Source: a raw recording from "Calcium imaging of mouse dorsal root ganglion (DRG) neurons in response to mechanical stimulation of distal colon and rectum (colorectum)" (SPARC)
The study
Colorectum, spinal nerves and attached DRGs were removed together and kept in 32–34°C Krebs solution. GCaMP6f was imaged during colorectal distension, mucosal shear and then chemical stimuli, to characterize colorectal afferents and locate them among ganglia.

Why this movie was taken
It is one of many recordings, not chosen for its content, and may be uneventful. It shows the T13 DRG of a 20.8-week male, zymosan group (treatment not explained). The file name gives the stimulus as mucosal shear, fluid flow along the colorectal lining; onset times are not recorded. "Lyr2" is not explained. VGLUT2 sensory neurons express the calcium sensor GCaMP6f; few serve the colon. Top: widefield fluorescence, reduced in size. Bottom: same field, aligned and lightly smoothed, showing each spot's rise over baseline relative to its surroundings (black none, white 5%). Field-wide changes are hidden there; focus shifts, movement or debris can light it up, and rings or crescents are probably dust. 175 frames, 0 to 34.8 s; one frame in 12 kept, so brief events can be missed. Scale not recorded; the record's pixel size and frame rate do not fit this file.

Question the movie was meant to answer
Does fluorescence change in any individual neurons of this ganglion during the recording, and if so where, when and for how long?

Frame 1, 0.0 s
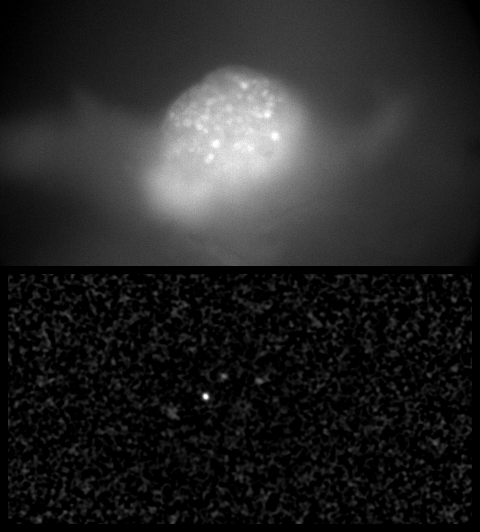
This T13 dorsal root ganglion holds the cell bodies of sensory neurons, each sending one axon branch to the periphery and another to the spinal cord. VGLUT2 neurons carry GCaMP6f, so the in-focus somata appear as bright dots across the upper ganglion. The lower part is a blur of out-of-focus cells, and fainter nerve tissue extends to either side. Resting brightness mostly reflects sensor level, resting calcium and depth, so a bright soma is not necessarily firing.

When a peripheral ending is excited, spikes travel along the axon and can invade the soma, where voltage-gated channels admit calcium. GCaMP6f brightens quickly, then fades over hundreds of milliseconds or more as calcium is cleared. Fluid shear over the colorectal lining tests whether any of these neurons has mechanosensitive endings there; most T13 neurons probably serve other targets.

Already one compact, soma-sized spot within the neuron cluster stands well above its baseline, probably a neuron whose calcium rose before or as recording began. Two fainter spots nearby could be weaker responders, while a diffuse patch at the ganglion's edge is less convincing. The other neurons show no clear rise. With stimulus onset unknown, this activity could be spontaneous, shear-evoked or left from earlier firing; its decay or recurrence will help separate a transient from a fixed artefact.

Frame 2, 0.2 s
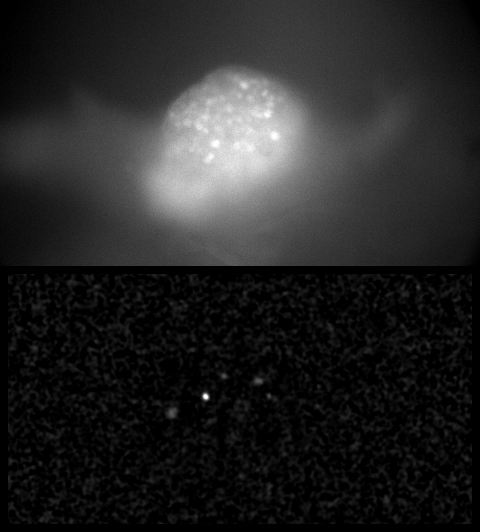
The most active neuron still holds raised calcium: its compact spot stays at the top of the display scale, so a modest decline or further rise would be hidden. Two-tenths of a second is too short to tell continued firing from slow clearance after an earlier burst, since calcium from a train of spikes can outlast a single-spike GCaMP6f transient, and a fixed artefact is not yet excluded.

The two weaker spots stay in place, little changed. The patch at the ganglion's edge also recurs, now rounder and more distinct, which makes it somewhat more credible than I first suggested; its broad, soft outline would suit a deeper, out-of-focus soma. Background noise has dropped, so this may be clearer detection rather than a new calcium rise. The same caution applies to a faint spot emerging beside a bright soma on the far side of the cluster, where slight movement could also produce it. Most neurons remain quiet, with no sign of a shear-evoked onset.

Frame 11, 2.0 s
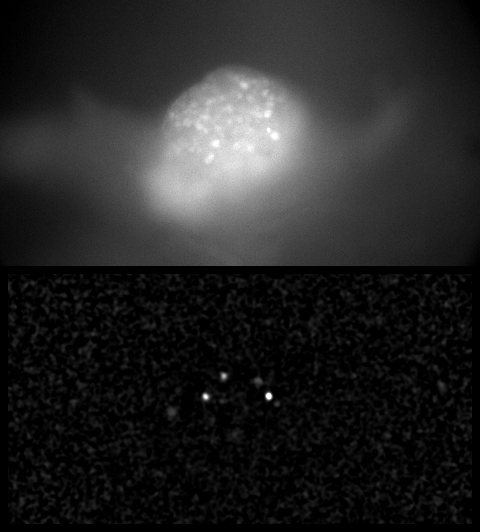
Two neurons are now accumulating calcium, so activity is spreading beyond the first cell. The strongest recruit is the faint spot beside the bright soma on the far side of the cluster. It climbs steadily from 0.2 s and reaches the top of the display by about 1.2–1.4 s, and a distinct small soma now stands out there in the raw fluorescence too. I had suggested slight movement, but this was probably the start of a real response. A climb lasting about a second suggests repeated spikes, with calcium entering faster than it is cleared; one spike would normally peak much sooner.

One of the two weaker early responders, the upper one, also strengthens, mainly between 0.8 and 1.2 s, and then holds. The first neuron stays high, perhaps just starting to fall, while the other weak spot and the edge patch fade slightly. These divergent time courses argue against a shared focus shift. Staggered onsets could reflect shear-evoked recruitment or independent ongoing firing.

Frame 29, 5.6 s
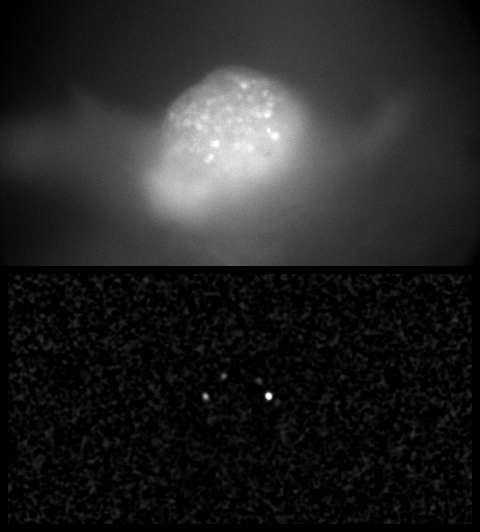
The first active neuron and the upper responder are now losing calcium, while the neuron recruited on the far side of the cluster stays high. The first neuron falls out of display saturation after about 2.6 s and then levels off near 4.6 s at a little over half its opening signal, which makes a fixed artefact unlikely. The upper neuron dims in steps: it dips by 2.8 s, partly recovers at about 3.6 and 5.2 s, and dips again. The swings exceed the noise at quiet sites, so this neuron is probably still firing in small, weakening bursts.

These declines take seconds. In a related colorectal DRG preparation, GCaMP6f usually returned to baseline within 1-2 s of evoked spikes (PMC6513768), so falling or intermittent firing explains the slow, interrupted fades better than clearance of one earlier load. The far-side neuron probably keeps firing, although its saturated display could hide a partial fall.

The diffuse edge patch fades into the background by about 4.8 s, so it was transient, but a deep soma and slight movement both remain possible. The other weak spot persists faintly, and no new neuron clearly joins. The separate time courses favour cell-specific activity, but cannot link it to shear.

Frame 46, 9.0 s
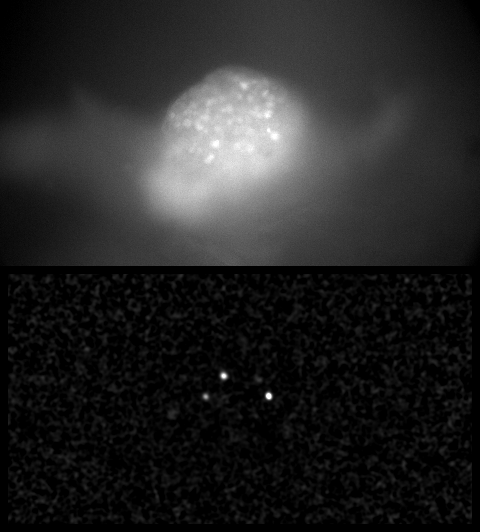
The upper neuron fires again. Its calcium drops to a low point at about 6.8 s, still above background, then climbs to reach or near the top of the display by 8.4-9.0 s. In raw fluorescence it goes from about 1.5% to 7% above baseline. This second rise is stronger than its first, and its climb of over a second suggests a train of spikes adding calcium faster than it can be cleared. A soma that empties and refills in place is hard to explain by debris, and the far-side cell does not change with it, which argues against a focus shift.

The first neuron has stopped its steady decline. It holds a plateau, edges up to a small peak at about 7.6 s, then dips slightly, so it is probably still firing rather than simply clearing an old load. The far-side neuron remains saturated, so it probably still fires, although a partial fall could be hidden. The other weak spot fades further.

The diffuse patch near the ganglion's edge returns in the same place from about 7.6 s and persists weakly to 9.0 s. A signal that goes and comes back at one fixed spot makes a deep, out-of-focus soma likelier. The upper cell's renewed firing could be intermittent spontaneous activity or a response to shear; one recurrence cannot separate them.

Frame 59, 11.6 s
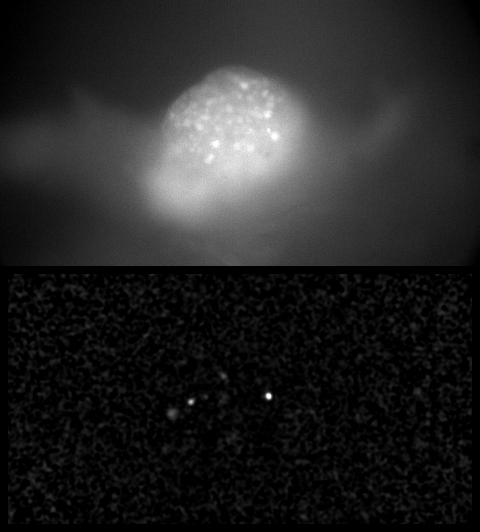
Another neuron is starting to load calcium as two earlier ones empty. It lies between the first active cell and the ganglion's near edge, was barely distinguishable from background at 9.0 s, and climbs from about 9.6 s to a bright, compact spot by 11.4-11.6 s, with a brief pause near 10.2 s. A rise lasting nearly two seconds again suggests accumulating spikes rather than one.

The upper neuron stays near its peak until about 10.2 s, then loses roughly three quarters of its signal by 11.6 s, as expected if its burst ended and pumps cleared the load. The first neuron leaves its plateau and falls by more than half between 9.2 and 10.2 s. That drop is much quicker than its earlier fade, which suggests that continued firing had been holding its calcium up. The far-side cell stays saturated, so it is probably still firing.

The patch near the edge stays faint, dips near 10.6 s and then brightens into a rounder disc by 11.6 s, in the place where it glowed at the start. Repeated rises at one fixed site fit a deep, out-of-focus soma. This one overlaps the new neuron's, so the two could share an input or coincide by chance. Such staggered bouts suggest cells firing on separate schedules, without showing whether shear drives any.

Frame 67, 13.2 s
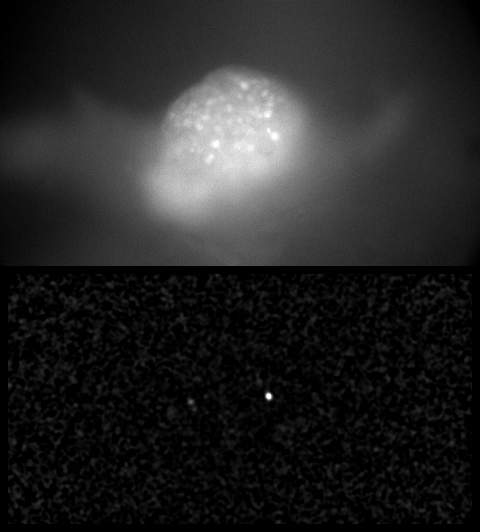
The newest neuron's bout is already ending. Its calcium peaks at about 11.4-11.8 s, pauses in its fall around 12.4-12.8 s, then drops to a dim spot by 13.2 s, still above background. The pause suggests a few late spikes before pumps clear the load. The overall fall resembles the first neuron's final drop, so the longer fade of that cell probably reflected residual firing more than slower pumps.

The diffuse edge patch fades over the same interval and is dim by 13.2 s. Having risen and fallen roughly with the new neuron, it may share an input with it, though its other rises did not coincide with that cell. The upper neuron is close to background by about 12.4 s, completing its second bout, and the first neuron is almost indistinguishable from noise.

Only the far-side neuron stays saturated at its centre, now for about 12 s, which favours sustained firing over slow clearance of one burst. It is not unchanged: its raw fluorescence has slipped since about 8-10 s, from roughly 11% to 9% above baseline, so firing has probably slowed somewhat. A faint speck beside the newest neuron at 13.2 s is too brief to count as a recruit.

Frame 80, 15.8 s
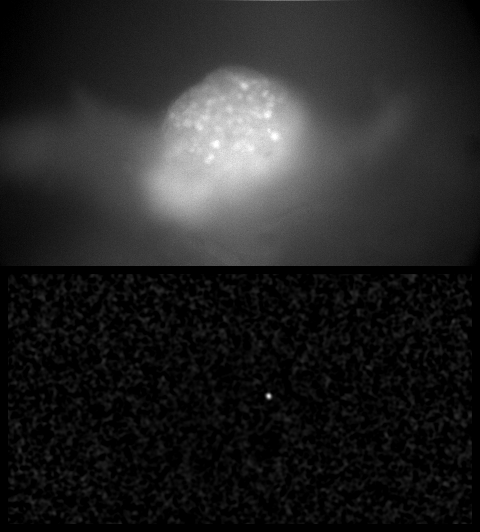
The far-side neuron is now clearly losing calcium, after holding its centre at the top of the display from about 1.0 to 15.4 s. Its raw fluorescence had already slipped after about 8-10 s and steadied near 13 s, so the final fall ends a slowly weakening plateau rather than a constant one. From about 14 s the decline steepens; by 15.8 s the spot has shrunk to a bright centre, and the small soma beside its bright neighbour is harder to pick out. Firing has probably slowed sharply or stopped, letting pumps and mitochondria outpace calcium entry.

The newest neuron finishes clearing its load by about 14.8 s, making its visible bout roughly 5 s long. The faint speck beside it disappears too and gains no support as a separate neuron. The diffuse edge patch reaches background near 14.6 s and then only flickers. No other cell clearly brightens. The ganglion is quieting, which could mean a stimulus is ending or simply that independent bouts have lapsed.

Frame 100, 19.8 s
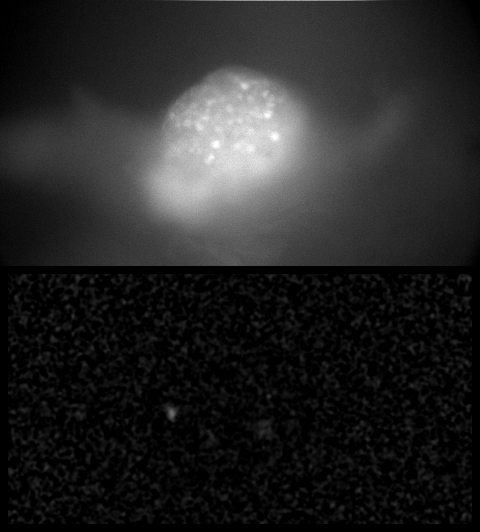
The far-side neuron is finishing its long bout, but not in one smooth fall. Its calcium drops quickly to about 17.2 s, pauses and rises slightly to about 18.2 s, then falls again to a trace by 19.8 s. The small rebound appears in the raw fluorescence too and suggests a few late spikes before pumps, exchangers and mitochondria finish clearing the load. Its calcium stayed visibly raised for nearly 20 s, longer than any other compact neuron's rise so far.

As it empties, the patch at the ganglion's near edge lights up again, faintly from about 16.6 s and strongly by 19.2-19.8 s, its brightest bout yet. It sits in the same place as in the opening seconds and at 11.6 s, while the tissue drifts only slightly and smoothly. Such repeated bouts at one fixed, soma-sized site make a partly out-of-focus neuron the likeliest source, although its soft outline leaves some doubt.

Two dim, broad patches at 19.8 s, over the bright deeper tissue and beside the pair of bright somata near it, are too new to interpret. None of the earlier compact responders reactivates, so there is no clear synchronous, shear-like recruitment.

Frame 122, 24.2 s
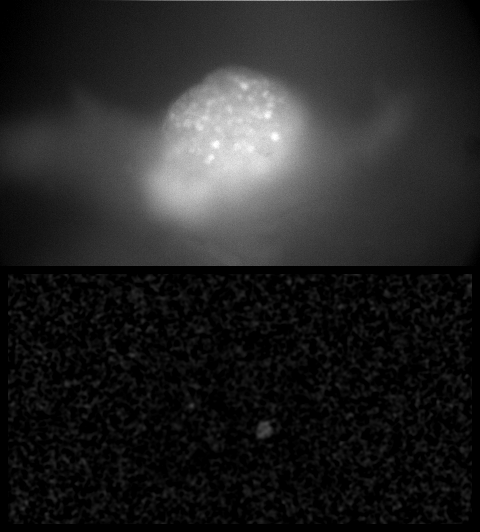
A neuron at the border of the blurred deeper tissue is now probably holding raised calcium. One of the two dim patches seen at 19.8 s gathers into a round, soma-like disc by about 21.2 s, then stays at a moderate level to 24.2 s, about 1.8% above baseline in raw fluorescence. Its steadiness and outline make a cell more credible. The disc is broader and weaker than the earlier responders, as expected of an out-of-focus soma whose signal is diluted by surrounding fluorescence, though a larger neuron or a lingering optical artefact could also look like this. A plateau of about 3 s suggests continued spiking balancing clearance.

The near-edge cell's strongest bout collapses between about 20.0 and 21.6 s, as fast as a brief spike train should clear. The far-side neuron completes its clearance. A faint compact speck recurs from about 21 s right beside the neuron that fired at 11.6 s. It is offset from that cell by about half a soma width, so it may be a weakly active neighbour rather than the same neuron firing again. Activity still passes between cells without synchrony, leaving its link to shear open.

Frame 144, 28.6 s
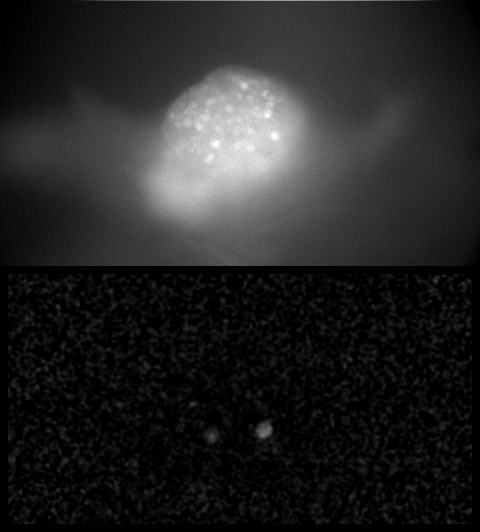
The neuron at the border of the deeper tissue is probably still firing, because its calcium is rising again rather than clearing. Its disc brightens to a small peak at about 25.0 s, dips back by 26.0 s, then climbs from about 26.4 s to a higher level by 27.6-28.6 s, all without moving or changing outline. That makes drifting debris less likely. After more than 7 s of raised signal, this uneven climb suggests varying spike rates, with calcium entry again exceeding clearance. The plateau I described at 24.2 s was therefore not its peak. Some caution is needed, because the whole ganglion shifts slightly at about 26.4-27.2 s, during the second climb; the peak at 25.0 s came before that shift.

A soft spot appears from about 27.4 s beside a pair of bright somata at the edge of the blurred tissue, where the other dim patch of 19.8 s lay, and strengthens by 28.4 s with a brighter centre and a dim halo. A deeper neuron could look like this, but so could a change of position beside bright somata just after the shift, so a new recruit is uncertain. The faint speck beside the 11.6 s responder persists but flickers, so weak firing there remains uncertain. The two rises overlap only loosely, which does not establish a shared shear response.

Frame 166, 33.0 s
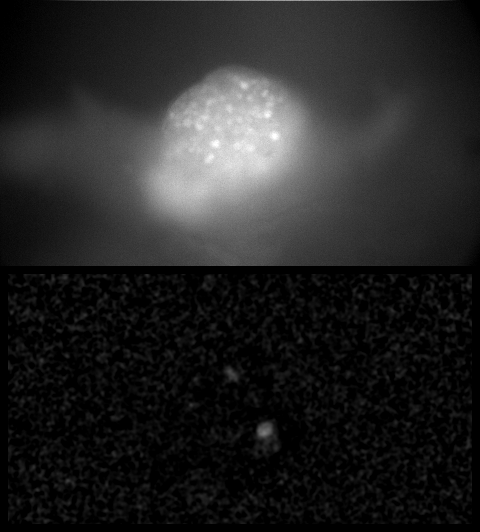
Another neuron among the in-focus somata may be starting to fire. A faint signal emerges about one soma's width from the upper neuron at around 29.4 s, recurs in place and is clearest near 33.0 s, though it reaches only about 1.5% above baseline. A build-up over more than three seconds would suit sparse, repeated spikes, but the spot is weak and elongated, so slight movement of a resting soma remains possible. The upper neuron itself stays near background, so this is not simply its third bout.

The signal at the border of the deeper tissue stops climbing and holds at about 2.4% above baseline, now raised for about 13 s. If this is a neuron, steady firing is probably balancing clearance. A dim, partly ring-like patch strengthens beside it, towards the ganglion's steep edge, which keeps a slow focus change or debris possible.

The soft spot beside the bright somata fades to a weak remnant by about 29.4 s. A brief burst could clear that quickly, but it also came just after the ganglion shifted, so it remains unresolved. Nothing here looks like coordinated recruitment by shear.

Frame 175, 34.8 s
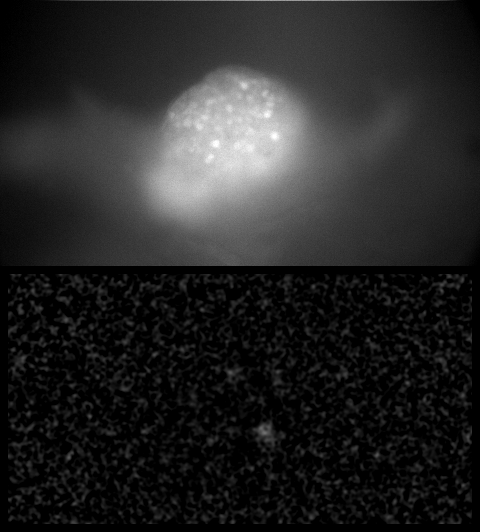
The ganglion ends the recording with little new activity. The signal at the border of the deeper tissue stays raised, about 15 s after it first appeared, as expected if an out-of-focus neuron keeps firing steadily. It looks dimmer and ragged at 34.8 s, but noise rises across the whole field in that frame, so this is not good evidence of calcium clearance. The ring-like patch beside it weakens while the disc holds, so the two are at least partly independent, though movement is not excluded. The possible neuron beside the upper cell stays weak but looks rounder by 34.2-34.4 s, slightly favouring sparse firing.

Overall, four compact neurons gave convincing calcium rises, all in the first 20 s: the first cell, the twice-active upper cell, the long-firing far-side cell and the later brief responder. The near-edge patch, which lit up repeatedly at one fixed site before about 21.6 s, is a probable fifth, and the border cell is another probable one. Their staggered bouts suggest separate firing schedules; without a stimulus time, shear-evoked and ongoing activity cannot be separated.

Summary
This T13 ganglion holds sensory neuron somata. Spikes arriving from peripheral endings, or arising in the ganglion, open calcium channels, and GCaMP6f reports the resulting calcium until pumps, exchangers and mitochondria clear it. A few neurons changed calcium on separate schedules while most stayed quiet. One was already high at 0 s, fell to a plateau from about 4.6 to 8 s, then dropped to near background by about 13 s. The far-side neuron rose from 0.2 s, kept its centre at the display ceiling from about 1.0 to 15.4 s while slipping slightly after 8-10 s, rebounded briefly near 18 s, and emptied to a trace by 19.8 s. The upper neuron strengthened at about 1 s, fell unevenly to a low at 6.8 s, then fired again until about 12.4 s. A fourth rose from about 9.6 s, peaked near 11.5 s and cleared by 14.8 s. A soft patch near the ganglion's edge lit up in place at the start, from 7.6 s, at 11.6 s and at 16.6-21.6 s; it is probably a deeper neuron. From about 20 s a broader, weaker signal at the border of the deeper tissue lasted to the end, probably another. Rises lasting a second or more suggest spike trains, although spikes were not recorded and no rise reached 3% within 0.2 s, the peak criterion used in a related study (PMC6513768).

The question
Yes: four compact, soma-sized spots in the in-focus cluster changed individually, with bouts of about 5 to 20 s. The 0.0 and 5.6 s frames show the first neuron's decline, the far-side neuron's recruitment and the upper neuron's weaker signal; 13.2 s shows the far-side neuron still high and the fourth fading. The near-edge patch (0.2, 11.6 and 19.8 s) and the border signal (24.2 and 34.8 s) are probable additions, while several faint patches remain unresolved. The movie answers where and when clearly for the four, but duration only partly: the first began before recording and the border signal outlasts it. It cannot say whether shear caused any response, or whether these cells serve the colon. In a companion recording of the same field, probably during distension, the far-side, upper and near-edge sites were also active, the far-side one already high at the start. That fits ongoing activity, though cells sensitive to both stimuli are not excluded.

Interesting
First, the upper neuron fired two bouts separated by a deep dip, the second stronger. This could reflect intermittent spontaneous firing or repeated peripheral input. I am confident of the recurrence, not its cause. Longer recordings with logged shear onsets, then with the nerve cut or blocked, would separate these.

Second, the first neuron took over 10 s to empty and the fourth about 3 s, but the first paused on a plateau and then lost more than half its remaining signal in about a second. In similar DRG somata GCaMP6f usually recovers in 1-2 s (PMC6513768), so residual firing probably explains more of the difference than slow clearance. I am moderately confident. Matched electrical spike trains in identified cells would test clearance directly.

Third, the far-side neuron stayed high for about 14 s beside a bright soma. This suggests a slowly adapting afferent or sustained intrinsic firing. I am moderately sure of sustained firing, but not of whether the neighbour stayed quiet, because the centre of that soma is clipped at the brightest recorded value and could not show a rise. Simultaneous electrophysiology, with lower exposure, colonic retrograde labelling and repeated shear, could test this.

